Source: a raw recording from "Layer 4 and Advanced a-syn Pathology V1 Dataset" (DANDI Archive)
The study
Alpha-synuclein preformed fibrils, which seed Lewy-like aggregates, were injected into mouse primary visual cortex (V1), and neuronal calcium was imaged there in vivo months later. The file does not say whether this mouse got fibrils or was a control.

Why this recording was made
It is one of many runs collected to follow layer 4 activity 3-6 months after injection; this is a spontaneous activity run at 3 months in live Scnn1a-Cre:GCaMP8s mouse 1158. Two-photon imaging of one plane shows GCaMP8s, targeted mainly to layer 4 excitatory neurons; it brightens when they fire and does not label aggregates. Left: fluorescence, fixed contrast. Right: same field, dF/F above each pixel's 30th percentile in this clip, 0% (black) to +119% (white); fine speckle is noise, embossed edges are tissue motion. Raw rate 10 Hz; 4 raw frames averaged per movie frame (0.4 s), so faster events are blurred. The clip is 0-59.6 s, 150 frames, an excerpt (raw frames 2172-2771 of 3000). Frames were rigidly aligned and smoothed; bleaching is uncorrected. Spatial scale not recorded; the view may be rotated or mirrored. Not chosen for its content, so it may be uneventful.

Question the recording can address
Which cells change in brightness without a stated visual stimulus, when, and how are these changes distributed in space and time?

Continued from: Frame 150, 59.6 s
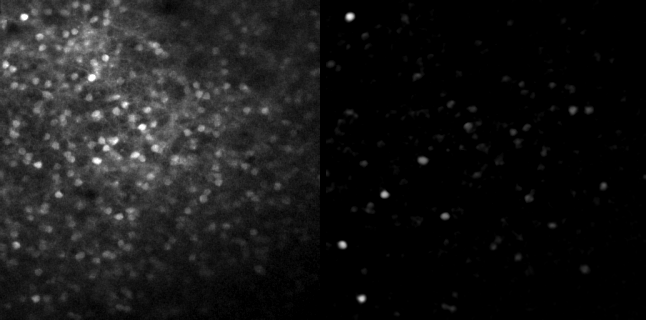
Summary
Layer 4 excitatory neurons in V1 receive thalamic input, excite one another and are restrained by unlabelled inhibitory cells. Spikes let calcium in and GCaMP8s brightens, then dims as calcium is cleared. Over 59.6 s the network alternated between sparse firing and about twelve larger, irregularly spaced rises in neuropil and somatic signal, for example near 1.6, 9.2, 24.4, 31.6, 40 and 54 s; the exact number depends on how small a rise is counted. Early events usually lasted 1-3 s and reached about 9-17% above baseline. Most from 31.6 to 48.8 s were larger, about 20-25%, and recruited more somata; between about 38 and 50 s they ran together without a return to baseline. Individual somata joined early, late or between events and often outlasted them.

Leaders changed continually. One soma led for much of the first 14 s; three near-aligned neurons led near 32 s; a sparse-tissue group joined at 42.4 s before activity moved into dense labelling at 44.0 s. The clip ended nearly silent, with scattered neurons elevated. Common drive plus local recurrent excitation would probably explain this pattern, but focus or intensity changes may have exaggerated the field-wide rises and collapses, and tissue motion obscured weak changes.

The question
Partly answered. The movie clearly shows that bright, compact somata change selectively and at different times: scattered at 0.0 s, in a close row at 32.8 s, grouped in sparse tissue at 42.4 s, and scattered again at 59.6 s. Widespread neuropil rises (1.2, 31.6, 42.4 s) accompany these changes, and recruitment is staggered and patchy. Less certain are faint somata, the true extent of the haze and cells at embossed edges (6.0, 9.2, 25.6 s). Barely labelled tissue rises and falls with the rest; coherent neuropil activity, known from layer 2/3 of mouse V1 (PMC5519560), and field-wide imaging changes could both do this. Frame averaging hides spike order, and the percentile baseline understates cells active for most of the clip. The cause of the activity, any rhythm and any alpha-synuclein effect cannot be determined.

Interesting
1. The dominant early soma lay below its own baseline by 32.8 s, during a later event, although it was still among the brightest resting cells and brightened by about 30% as that event began. Its strong firing had probably stopped through adaptation, inhibition or loss of input, but it was not shown to be silent, and focus may have drifted. Volumetric imaging with a calcium-independent reference label, over the whole run, would test this.

2. Close neighbours could fire together or take turns: three were co-active at 32.8 s after staggered onsets, while another pair exchanged the lead at 35.2 s, then rose together at 39.6 s. Shared input with separate local control is plausible; I am moderately confident in the timing, not the wiring. Faster imaging with single-cell holographic stimulation could test coupling.

3. Activity in the sparse tissue sometimes led or was locally strongest (35.2, 42.4 s). This could mark a local subnetwork or input zone, though uneven labelling and focus may contribute; confidence is low to moderate. Repeat runs with cell-by-cell correlations, thalamic axon imaging and retinotopic mapping would test it.

